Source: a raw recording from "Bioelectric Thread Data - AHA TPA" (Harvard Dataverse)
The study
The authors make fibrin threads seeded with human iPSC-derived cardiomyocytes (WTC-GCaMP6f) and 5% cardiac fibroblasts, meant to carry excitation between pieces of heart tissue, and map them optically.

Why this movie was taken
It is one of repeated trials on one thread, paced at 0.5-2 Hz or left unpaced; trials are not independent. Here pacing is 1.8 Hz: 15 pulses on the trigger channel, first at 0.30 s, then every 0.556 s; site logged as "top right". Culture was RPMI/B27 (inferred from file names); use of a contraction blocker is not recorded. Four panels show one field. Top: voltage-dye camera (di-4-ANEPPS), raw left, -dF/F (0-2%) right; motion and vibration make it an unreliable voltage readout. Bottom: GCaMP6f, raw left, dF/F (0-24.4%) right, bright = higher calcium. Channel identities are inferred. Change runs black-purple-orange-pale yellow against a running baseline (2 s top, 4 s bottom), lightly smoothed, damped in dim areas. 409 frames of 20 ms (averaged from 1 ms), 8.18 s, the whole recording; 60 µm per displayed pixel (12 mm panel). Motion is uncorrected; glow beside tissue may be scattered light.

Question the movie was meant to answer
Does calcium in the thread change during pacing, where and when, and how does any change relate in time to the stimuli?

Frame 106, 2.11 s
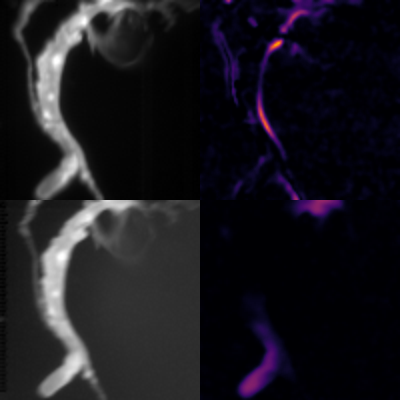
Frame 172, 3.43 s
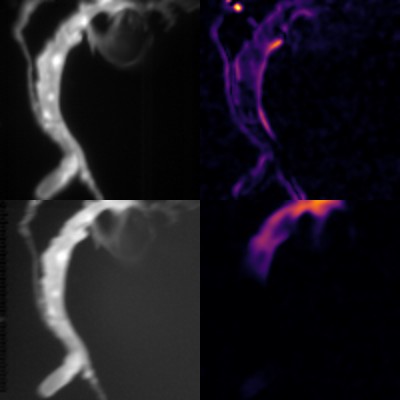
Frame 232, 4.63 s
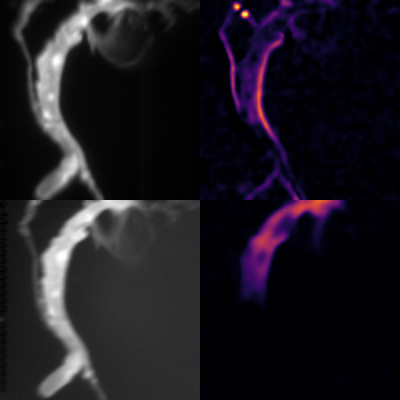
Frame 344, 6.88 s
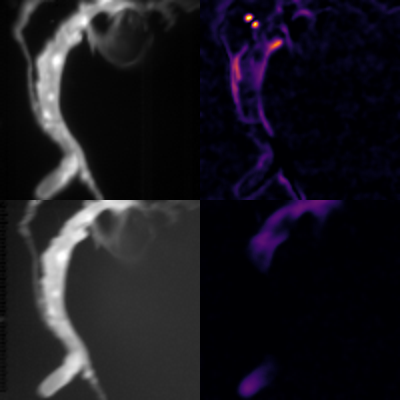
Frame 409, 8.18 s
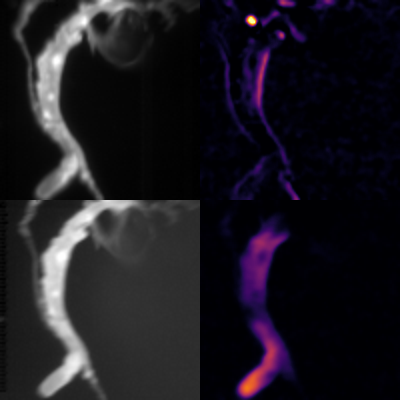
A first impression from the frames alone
The thread jumps from one beat per two pulses to one response per pulse with no change in pacing rate. Seen: five beats about 1.1 s apart, then the pacing-side end answers the 4.75 s pulse (active at 5.13 s) and every analysable pulse afterward, rising 0.17-0.26 s after the pulse instead of about 0.1 s. The first extra pulse to capture comes no later after the preceding beat than pulses that failed. Known: periodically driven cardiac tissue can hold either a 2:1 or a 1:1 rhythm at the same rate (bistability), because the short cycles shorten refractoriness. Inference: this thread sits in such a window and something small tipped it. Because the source may be outside the field, 2:1 could also be conduction block between electrode and field rather than failed capture.

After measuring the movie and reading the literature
Paced heart thread switches from half-rate to full-rate following
In two recordings of one lab-grown heart-cell thread stimulated at a fixed 1.8 times per second, it answered every second pulse at first and then every pulse, both times passing through the same short sequence of late waves and one lost wave.

The thread does what the first reader saw. At the edge nearest the electrode, calcium rises after alternate pulses (4 of 8), then after 6 of 6 analysable pulses from 4.74 s, with unchanged pulse spacing. The first extra pulse to succeed came 0.480 s after the previous upstroke; earlier ones failed at 0.482-0.485 s. Later timing therefore did not decide the outcome. Two details need correcting. Only the first two extra responses are very late (0.24 s); the delay then settles near 0.14 s, against 0.07 s before. And the thread does not follow as a whole at once: the third extra wave is lost 3.4-4.3 mm along it.

The strongest new evidence is repetition, on a small count. Of three movies at 1.8 Hz, two (021, 020) contain the switch. Aligned on it, their traces agree at r = 0.996-0.998, including the late pair and the lost wave. They are not one recording exported twice: their pixel noise is uncorrelated. The third, 019, starts with a wave lost at the same place and then follows every pulse; its switch is inferred to precede recording, and its edge trace cannot confirm that. One movie at 1.6 Hz answers every pulse; one at 1.9 Hz answers every second one. All come from one thread.

What drives the switch is untested. Slow rate adaptation is the best guess, at about 50%. Calcium transients narrow by 1.5-3 ms per beat during half-rate following and much more afterwards, which would favour continued full-rate following. Against it, 1.9 Hz shows equal narrowing with no switch, and 020 switched at a width at which 021 still failed. Bistability (about 25%) would need a return switch or both rhythms persisting; neither was recorded. A change in stimulus strength (about 18%) cannot be excluded because current is not in the data. Calcium width is only a proxy for refractoriness, as the voltage panel is unusable.

Where failed pulses fail is also open. Edge tissue shows no positive bump at failed pulses, in a fit that recovers a 5% injected one, but tissue between electrode and field is invisible. An ectopic source is unlikely: later waves are locked to pulses and enter from the same edge.

Display processing, 20 ms averaging or motion did not make this: it is in the raw calcium channel, at 3-10% scale of brightness, over hundreds of milliseconds and millimetres of travel.

The dataset record does not mention it, and no paper was found. Coexisting 1:1 and 2:1 rhythms are known in heart cells and muscle, as cited in PMC5832261. What is left is a repeated fixed-rate switch in a human engineered thread, and a caution: a following rate judged over a few seconds depends on when one looks.

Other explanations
1. True bistability, both rhythms stable at 1.8 Hz, flipped by a small disturbance: about 25% as the whole account. For: no later coupling at the flip; no common width threshold; large fall in width afterwards. Against: no reverse switch in 2 of 2 and no hysteresis test. It can coexist with slow adaptation.
2. Stimulus strength or electrode contact changed: about 18%. For: current is not in the data and it explains capture at unchanged coupling. Against: the same path twice, and graded dependence on rate (one movie each at 1.6 and 1.9 Hz). Not excluded.
3. Block between electrode and field rather than failed capture (where, not why; roughly even odds). At 11 failed pulses in 021 and 020 (4+2) and 023 (7, of which some may share decay shape) no positive bump was fitted in edge tissue: 021 0.004 +/- 0.002, 020 0.003, 023 -0.014 of range, while a 5% injected bump was recovered as 0.054, 0.053 and 0.036. The right-most strip (x 136-144) is noisier (-0.030 +/- 0.019, 0.003 +/- 0.026, 0.002 +/- 0.010). Tissue further right is too dim. Correct total of failed pulses tested: 4+2+7=13.
4. Ectopic source for the sixth wave: under 3%. 6 of 6 later waves are locked to pulses and enter from the same edge; unpaced 003 has 1 beat in 8 s, starting mid-thread.
5. Display, motion or splicing artefact, or one recording exported twice: under 1%. Pixel noise of 021 and 020 at the aligned shift is uncorrelated (-0.003 to 0.005; self control 1.0).

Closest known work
- Nearest opened: PMC5832261 (passages only). Its introduction says rate hysteresis was shown earlier for changes between 1:1, 2:1 and 2:2 rhythms, citing Hall, Bahar & Gauthier 1999 (cardiac muscle) and Yehia et al. 1999 (single ventricular cells, '1:1 to 2:1'); neither original was opened. Same: 1:1 and 2:1 near one rate. Left as new: a 2:1 to 1:1 switch at fixed rate in a human iPSC thread, with the same late-late-lost sequence in 2 movies.
- PMC3630331 (opened, a check, passages only): canine ventricle; discusses 2:1 and Wenckebach rhythms far from a pacing site that is 1:1. Same kind as the lost third wave; no fixed-rate switch in the passages read.
- PMC5570338 (opened, a check, passages only): human stem-cell cardiomyocyte monolayers; capture scored over 8 s against stimulus strength; no spontaneous switch in the passages read.
- PMC5641936 (opened): nothing relevant in the passages.
A last search, on Wenckebach block in engineered tissue, was not run (limit reached).

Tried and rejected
- Voltage panel for action potentials: unusable.
- Far-right tissue (x above 148): 3-5% signal with noise and drift, uninformative.
- Later timing of the captured pulse: rejected, 0.480 versus 0.482-0.485 s.
- Common calcium-width threshold: not supported.
- Aligning 019 at the edge: its edge trace matched better two pulses away from the inferred switch time (0.988 against 0.982 with 020). Periodic 1:1 beats cannot fix alignment there; only 'up' and 'end' (0.987, 0.981 with 020) put the best shift at zero. Its wave before the lost one also reached 'up' about 0.04-0.06 s sooner after its pulse than in 020 and 021. So 019 supports the sequence only by inference.
- Time above a fixed level also falls over 2:1 beats (0.503 to 0.475 s in 021), but bleaching would do the same, so it is not used.
- 020 as a shifted copy of 021: rejected by noise correlation, and a left-fibre event at +2.3 s in 020 has no detected match in 021.

